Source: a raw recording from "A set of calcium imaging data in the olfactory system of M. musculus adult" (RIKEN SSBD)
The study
In vivo two-photon GCaMP imaging at several levels of the adult mouse olfactory system, comparing activity during nasal airflow and during odors at several dilutions. Most recordings are narrow strips scanned at about 28 Hz to follow single sniff cycles.

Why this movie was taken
It is one trial of a concentration series that includes valeraldehyde, benzaldehyde and blank trials. The odor here is benzaldehyde 1:8100 (read from the file label). The mouse is alive and tracheotomized, with artificial sniffing, one cycle per 0.6 s (inferred). Mitral/tufted cells of the olfactory bulb (dendrites in glomeruli, inferred) express GCaMP3, brighter when calcium rises. Both panels show the same 509 x 24 µm strip, 0.66 µm per pixel, enlarged 3x. Top: fluorescence, fixed contrast, lightly smoothed. Bottom: dF/F against the mean of 48-53 s, 4 µm blur, offset not subtracted; black no change, red +30%, yellow +80%, white +150% or more, blue -25%, cyan -50%. 207 frames, 0.106 s apart, each the mean of 3 scans, cover 48.0-69.8 s of a 73 s recording. Stimulus times are not recorded; onset near 55 s is inferred from other trials. No motion or bleaching correction.

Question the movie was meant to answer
Does fluorescence along the strip change around the inferred odor time, and if so where, when and in which direction?

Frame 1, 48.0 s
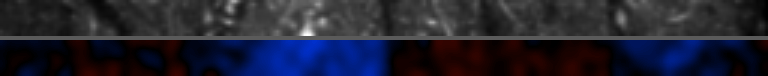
The strip crosses the input layer of the olfactory bulb, where mitral and tufted cells send dendritic tufts into glomeruli. Each glomerulus collects axons from sensory neurons expressing one odorant receptor, so its tufts share excitatory input, while periglomerular and short-axon cells inhibit within and between glomeruli. GCaMP3 in the tufts reports calcium entering during synaptic drive and spiking, smoothed over a few hundred milliseconds. Because the tracheotomized mouse is sniffed artificially, air reaches the nose at a fixed rhythm, and airflow alone can drive some glomeruli: in other work about half responded to airflow, by amounts that varied between glomeruli [PMC13116878]. The trial asks what dilute benzaldehyde adds to that, or suppresses.

No odor is expected yet, but the glomeruli are not uniformly at rest. Calcium in one domain roughly 90 µm wide, about the size of a glomerulus, lies near 15% below its own 48-53 s mean, and a smaller domain farther along is about 7% low, while the tissue between them is near or slightly above its mean. The large domain ends sharply at a dark gap in the neuropil, which favors a glomerular boundary over movement. Since the reference averages several sniffs, these glomeruli are probably in a trough of ongoing activity, perhaps airflow-locked; one frame cannot show a rhythm.

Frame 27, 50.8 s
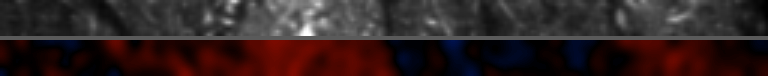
Before any odor is expected, the glomerular tufts are already cycling with each artificial sniff. Calcium in the large domain swings from about 13% below its mean to 10-15% above it and back every 0.6 s (high at 48.3, 49.0, 49.5, 50.1 and 50.7 s), which supports the earlier guess of a trough in ongoing activity. A cycle this regular is what rhythmic airflow would impose if it excites sensory axons and, through them, the tufts.

The smaller distant domain rises and falls with the large one at about two thirds of its amplitude. The neighbor across the dark gap follows the same rhythm but about 0.2 s later, so it is high at 48.4 and 50.3 s while the large domain is falling, and slightly low at 50.8 s while the large domain is high. Tissue landmarks hold their places, so movement is an unlikely cause. Glomeruli are known to prefer different sniff phases; here input timing or interglomerular inhibition could probably produce the delay. An odor response must therefore outlast or exceed this cycle.

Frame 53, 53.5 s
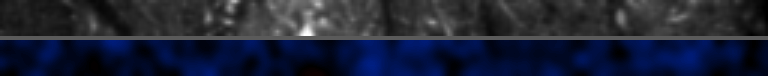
The glomeruli keep cycling with the sniff, each at its own phase, before the expected odor time. The large domain leads and the neighbor follows about 0.2 s later: the large one is 9% above its mean at 51.2 s while the neighbor is as far below, and by 52.1 s, after the large domain has peaked and fallen, the neighbor is at its own peak, up to a second dark gap that is probably its other border. The distant domain peaks with the large one. Tissue on the other side of the large domain pulses weakly, by 4-5%, slightly after it.

A fixed lag within every sniff could come from earlier sensory input to the large domain or from inhibition that delays the neighbor. At 51.7 and 53.5 s nearly the whole strip is 5-7% low. On both occasions the large domain is climbing out of its trough while the neighbor is still falling into its own, so this is a brief overlap of phases rather than suppression. The swings keep their size through the interval, which tells us that no odor response has begun.

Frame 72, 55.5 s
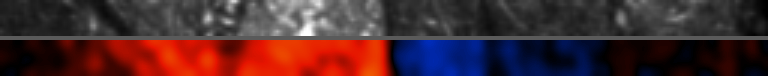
Mitral/tufted tufts now respond beyond their airflow cycle, probably to the first benzaldehyde-laden sniff. The large domain makes an ordinary swing, low, high, low at 54.6, 54.9 and 55.2 s. By 55.5 s, within 0.3 s, its calcium jumps from about 14% below its mean to just over 30% above, well past the 11% peak one sniff earlier. The adjoining domain on the side away from the dark gap, previously only weakly modulated, rises from 7% below to almost the same level, so a second glomerulus has probably been recruited.

The rise stops at the dark gap, as expected if odorant receptor identity selects which glomeruli receive input. The neighbor beyond is about 13% low, slightly deeper than its pre-odor troughs of about 10%; interglomerular inhibition could contribute, but its usual trough falls here too. The distant domain, which peaked with the large one at 54.9 s, is only at its mean, arguing against a uniformly stronger airflow drive. Later sniffs must show whether this lasts.

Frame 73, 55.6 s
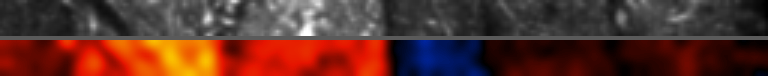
The second glomerulus is now the stronger responder. Within about 0.1 s, calcium in its mitral/tufted tufts climbs from roughly 30% to 55% above its mean, locally near 70%, while the large domain beside it has stopped rising and slips slightly. The two now divide along a sharp line, supporting the earlier guess of separate glomeruli with different receptor input. The second probably receives its drive slightly later or for longer within the sniff, as it also lagged by nearly 0.1 s during plain airflow. The large domain is probably passing its sniff peak, though slow GCaMP3 decay would hide how fast its drive ended. A weaker rise, to about 15%, extends through the tissue at the second glomerulus's outer edge.

The neighbor across the dark gap is still about 8% low, though its usual rise should be under way, while tissue beyond the second gap moves from 5% below its mean to slightly above. That change could be the ordinary airflow cycle or weak odor drive. It shows that the low on this side was not one uniform inhibition. The neighbor's own low now looks prolonged, which inhibition from its active neighbors could probably explain.

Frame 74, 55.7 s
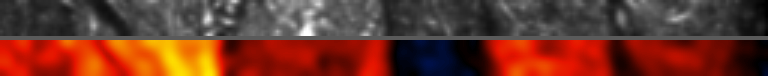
Benzaldehyde-linked activity is now reaching glomeruli one after another within the same sniff. Beyond the second dark gap, a domain about 80 µm wide, bounded on its far side by another dark border, jumps from 6% to roughly 30% above its mean in 0.1 s. It is probably a third glomerulus with later input, so its earlier recovery now looks more like the start of a response than the ordinary cycle. Weaker rises, to 18% and 28%, appear in the distant domain and in the tissue outside the second glomerulus, which itself stays highest, near 60%. The distant domain's rise is late and about twice its usual sniff peak.

The large domain meanwhile slips to about 20%, probably between two pulses of drive, while the others are still climbing. Different receptor affinities, odor arrival times or local inhibition could set this order.

The neighbor between the gaps should be peaking now, about 10% above its mean as in earlier sniffs, but it stays 3% below. It has missed its airflow pulse while tissue on both sides is excited, which fits interglomerular inhibition or interrupted input better than a merely delayed cycle.

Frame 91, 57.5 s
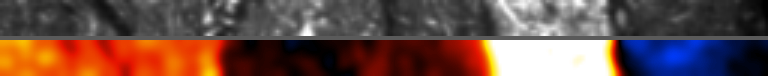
Benzaldehyde now drives opposite responses in adjoining glomeruli. In the third glomerulus, mitral/tufted tuft calcium climbs from about 30% to near 90% by 56.0 s, passes 150% by 56.4 s and goes on rising until about 57 s. Its sensory neurons probably bind this dilute odor with high affinity. Strong input and slow GCaMP3 decay largely fuse successive sniffs, leaving only a shallow ripple in the fluorescence.

The distant domain next to it does the reverse, falling from nearly 20% above its mean to near it by 56.0 s and about 15% below by 57.5 s. It stays low even when the large domain, its former partner, peaks at 56.6 and 57.2 s, and its sniff pulse shrinks, so this is suppression rather than a trough. Inhibition from the third glomerulus could cause it, as could inhibition from the other active glomeruli or weaker receptor input.

The large and second domains still pulse every 0.6 s, now from raised baselines. The neighbor between the gaps stays slightly below its mean until about 56.1 s, then resumes with peaks above 20% at 56.3 and 56.9 s, larger than before the odor, so its inhibition lasted about one sniff and a weaker excitation followed.

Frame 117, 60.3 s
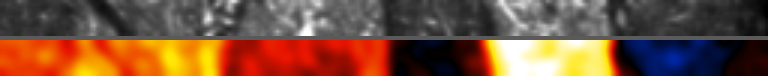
The odor response has settled into sustained activity with the sniff rhythm riding on it. Mitral/tufted tufts in the large domain reach 35-40% above their mean at each sniff peak and return close to it between sniffs (57.5, 59.3 and 59.9 s), on a 0.6 s cycle. The neighbor between the gaps runs nearly in opposition, about 0.28 s behind. The second glomerulus pulses without returning to its mean. The tissue outside it is also raised but peaks at a different moment (57.5 and 59.3 s), so it is probably a separate glomerulus rather than the second one's edge. Along the border between these two, a narrow band beside a bright process is climbing, from about 40% to 60%, while the second's peaks slip from near 77% to 65%; a slowly recruited juxtaglomerular cell or a separate bundle of tufts could produce this.

The third glomerulus remains the strongest but is slowly fading: patches below 150% spread from 58.5 s, and by 60 s it ripples with each sniff. Receptor adaptation or presynaptic inhibition of sensory axons could explain the fade. The distant domain sinks to 10-17% below its mean and its sniff pulse shrinks to about a third of its earlier size, so suppression both lowers its baseline and removes most of its airflow drive.

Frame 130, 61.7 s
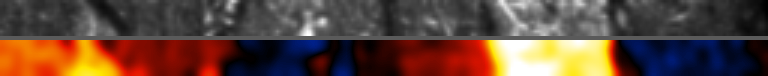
The odor-driven activity is ending in the second and large glomeruli. The second's peaks still reach about 60% at 60.8 s, but at the next sniff it manages only 38%, and by 61.7 s it is below 20%. The large domain's sniff peak shrinks less, from 33% at 60.7 s to 27% at 61.3 s, and its next trough dips slightly below the mean at 61.7 s. The sharp loss after about 61.2 s probably marks the end of odor delivery; in the blank trial of the same series, the large domain's activity also changes abruptly near 61.4 s. Tissue outside the second stays near 50%, supporting a separate glomerulus, and the band along their border keeps climbing, to about 70%, while the second beside it falls.

The third glomerulus still fades slowly, but its sniff ripple is now plain: it is fuller at 60.5 and 61.7 s, when the large domain is low, and weaker at 61.4 s. So drive still arrives each sniff, later than in the large domain.

The neighbor between the gaps reaches about 17% above its mean at 61.7 s, still in opposition. The distant domain nearly regains its mean at 61.4 s, then falls again, so its suppression is perhaps loosening but has not ended.

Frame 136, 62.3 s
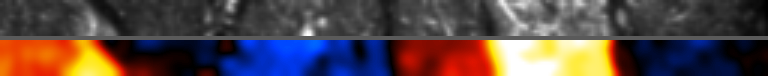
The second and large glomeruli have lost their odor-raised baseline, while airflow continues to drive the strip. Tuft calcium in the second falls from just under 20% above its mean to around zero, with almost no sniff pulse. The large domain still peaks on schedule at 62.0 s, but only near its mean, after peaks of roughly 33% and 27% in the two previous sniffs, and it then sinks about 17% below, deeper than its pre-odor troughs. This goes beyond simple odor washout: adapted sensory axons or lingering inhibition could weaken airflow drive too.

The neighbor still alternates with it, dipping to its mean at 62.0 s and reaching about 20% by 62.3 s, which argues against a general loss of airflow. The distant domain briefly regains its mean at 62.0-62.1 s, firmer evidence that its suppression is lifting as the large and second glomeruli fall silent, even though the third glomerulus stays above 100%.

Tissue outside the second remains near 45%, and the narrow band along their border climbs to about 80% while everything beside it declines. Its calcium has risen slowly for several seconds, so it is probably a distinct cell or tuft bundle, driven or released from inhibition on its own schedule.

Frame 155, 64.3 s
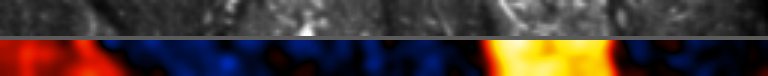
The strip is returning toward its airflow cycle, but unevenly. The third glomerulus falls from peaks near 126% to about 110% over two seconds, far slower than GCaMP3 decay alone, and still swings by 25-35 points each sniff. Its tufts are therefore probably still driven, perhaps by benzaldehyde lingering at high-affinity receptors. The glomerulus outside the second declines from about 45% to 22%, and the band along their border, after its late peak near 62.4 s, drops from 80% to below 30%.

The second glomerulus settles a few percent below its mean, no lower than its pre-odor troughs. The large domain stays depressed at first, peaking 2-5% below its mean at 62.6 and 63.2 s with troughs near -20%. At 63.8 s its peak rises above the mean again and the swing is back to its pre-odor size, about 25 points, so most of the weakening lasted only two or three sniffs while a slightly low baseline remains. Adaptation or lingering inhibition could explain both.

The distant domain again pulses with the large one, reaching about 4% above its mean at 63.2 s, so its suppression has largely lifted. The third glomerulus is still strongly active, which weakens, without excluding, the idea that it imposed that suppression.

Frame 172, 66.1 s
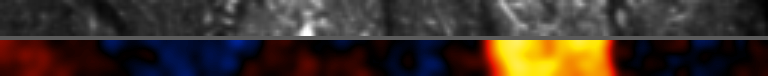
Airflow pulses are back through most of the strip, while the third glomerulus holds its odor-raised activity. Tufts in the large domain climb from about 16% below their mean at 64.7 s to 5-7% above it at 64.9-65.0 s, and peak again near 65.6 and 66.2 s. The neighbor follows about 0.2 s after each peak (64.6, 65.1 and 65.8 s), as it did before the odor. At 65.5 s the large domain is climbing out of its trough while the neighbor is falling into its own, so both are briefly low.

The distant domain rises within a few hundredths of a second of the large one, to 8-10% above its mean at 65.6-65.7 s, so their pre-odor partnership has returned.

The third glomerulus swings by about 30 points each sniff, from near 70% to 100%, peaking while the large domain is in its trough. Before the odor it barely pulsed, so each sniff still brings it strong drive; persistent receptor binding would do this more readily than slowly ending tuft excitation. With the distant domain free of suppression, inhibition simply scaling with the third's activity looks less likely. Outside the second, calcium falls from about 22% to 10%, mostly after 65.5 s, probably as residual odor drive ends.

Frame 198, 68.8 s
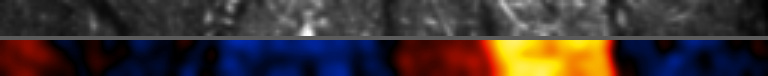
Airflow sets a reproducible order across the glomeruli, and the third glomerulus is still driven each sniff on top of a slowly fading response. Frames three sniffs apart match closely (66.1 with 67.9 s, 66.5 with 68.4 s, 67.0 with 68.8 s), as a 0.6 s rhythm requires. On that period the large domain peaks first (67.5 s), the distant one almost with it, the second less than 0.1 s later, the neighbor 0.2 s later as the large domain falls, and the third last, about 0.3 s later, in the large domain's trough.

Tuft calcium in the third glomerulus drops to about 52% above its mean near the large domain's peak at 67.5 s, regains 86% by 67.7 s, and is down again to 47% at 68.0 s. Residual calcium or slow GCaMP3 decay cannot produce that rise, so sensory drive probably persists. At matched phases it has lost about 10 points since 66.1 s.

The distant domain dips with the large one, free of lasting suppression. Outside the second glomerulus, calcium makes a small late pulse to about 15% at 67.0 s but settles near 9%, so its decline is mostly real, with a little sniff phase on top.

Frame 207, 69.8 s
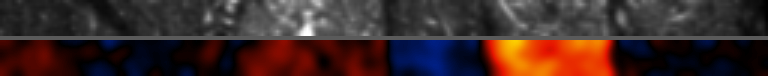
Airflow now sets the pace in most glomeruli, and the third still carries an odor-raised signal. Tufts in the large domain rise from about 15% below their mean to 8-10% above within 0.2-0.3 s, at 69.2 and 69.8 s, then decline over about 0.4 s, as fast sensory input and slower GCaMP3 decay would produce. These swings match those before the odor, so its weakening has reversed.

The third glomerulus drops from nearly 80% to about 45% at those peaks and recovers by 69.5 s, with only slow further fade. The tissue outside the second makes its small pulse at the same late phase, so both probably receive late input each sniff. The strip shows almost no sideways movement with the sniff and a cell beside the third barely ripples, so axial movement is an unlikely source.

The distant domain returns to its mean with the large one at 69.2 s and is still there as the neighbor rises. Benzaldehyde thus left lasting excitation mainly in one glomerulus, while excitation in the large and second glomeruli and suppression in the distant one were transient.

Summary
Mitral/tufted cells send tufts into glomeruli, each fed by sensory axons sharing one odorant receptor, while local interneurons can inhibit within and between glomeruli. From 48 to 55 s, tuft calcium already cycled every 0.6 s, probably because artificial sniffs excite sensory neurons, with the large domain peaking 0.2 s before its neighbor. At 55.5 s the large domain and the second glomerulus rose together. The second continued to 55% at 55.6 s, and the third followed at 55.7 s, passing 150% by 56.4 s. The neighbor missed one sniff pulse, then resumed. The distant domain rose briefly, then fell about 15% below its mean by 57.5 s. Sniff pulses rode on these changes. The second glomerulus and large domain lost their raised baseline between 61.2 and 62.3 s, and the distant domain's suppression had largely lifted by 63.2 s. The glomerulus outside the second declined more slowly, and a band on their border peaked only at 62.4 s. At 69.8 s the third still stood about 45% above its mean, at the low point of its sniff cycle.

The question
Yes. Activity departs from the airflow cycle at 55.5 s, close to the inferred onset. The large and second domains rise until about 61.2 s, and the glomerulus outside the second until about 65.5 s. The third increases most and longest (55.7-69.8 s). The distant domain decreases (56.5-61.5 s). The neighbor between the dark gaps drops one pulse near 55.7 s, is mildly raised for a few sniffs, and otherwise keeps its rhythm. In the blank trial none of these lasting rises appears apart from small ones (the third gains about 7%), and the distant domain goes up rather than down, so odor is the likely cause here. The blank is not silent, however: from about 55.1 to 61.4 s its large domain falls some 30% and nearly loses its sniff pulse while its neighbors keep theirs. Switching the air path therefore probably changes something in the stream, and the large domain's resting cycle may not be airflow alone. Those times suggest an odor window of about 6 s, but stimulus times are unrecorded and each condition checked is a single trial.

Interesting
1. The third glomerulus stays raised for 14 s and, afterwards, swings by about 30 points each sniff although it barely pulsed before the odor. Retained odor at high-affinity receptors could sustain it. Stronger benzaldehyde (1:900) excited it less and more briefly; in other work sensitive glomeruli often respond less at higher concentration, through inhibition [PMC11908152], though carry-over between trials could contribute. I am confident of the persistence, less so of the cause. Recording odor concentration in the nose and imaging sensory axon calcium or glutamate release would test this.

2. The distant domain is suppressed beside the third glomerulus, yet recovers while the third stays above 100%, as the large and second glomeruli fall. At 1:900 it was suppressed too, with the third far less active. Inhibition probably comes from elsewhere or adapts; strong lateral inhibition is known to come from only a few, scattered glomeruli [PMC6367436]. Reduced receptor input is also possible. The dissociation is fairly sure, the mechanism unknown. Imaging its sensory input and blocking GABA receptors locally would separate these.

3. From 62 to 63.3 s the large domain's airflow peaks fall below pre-odor levels, then return above its mean from 63.8 s. After the blank it rebounds upward instead, so the dip follows excitation rather than the switch. Receptor adaptation or presynaptic inhibition of its axons could explain this. Confidence is moderate, because the 1:900 trial shows little of it. Repeated odor and blank trials, with and without GABA-B block, would test it.

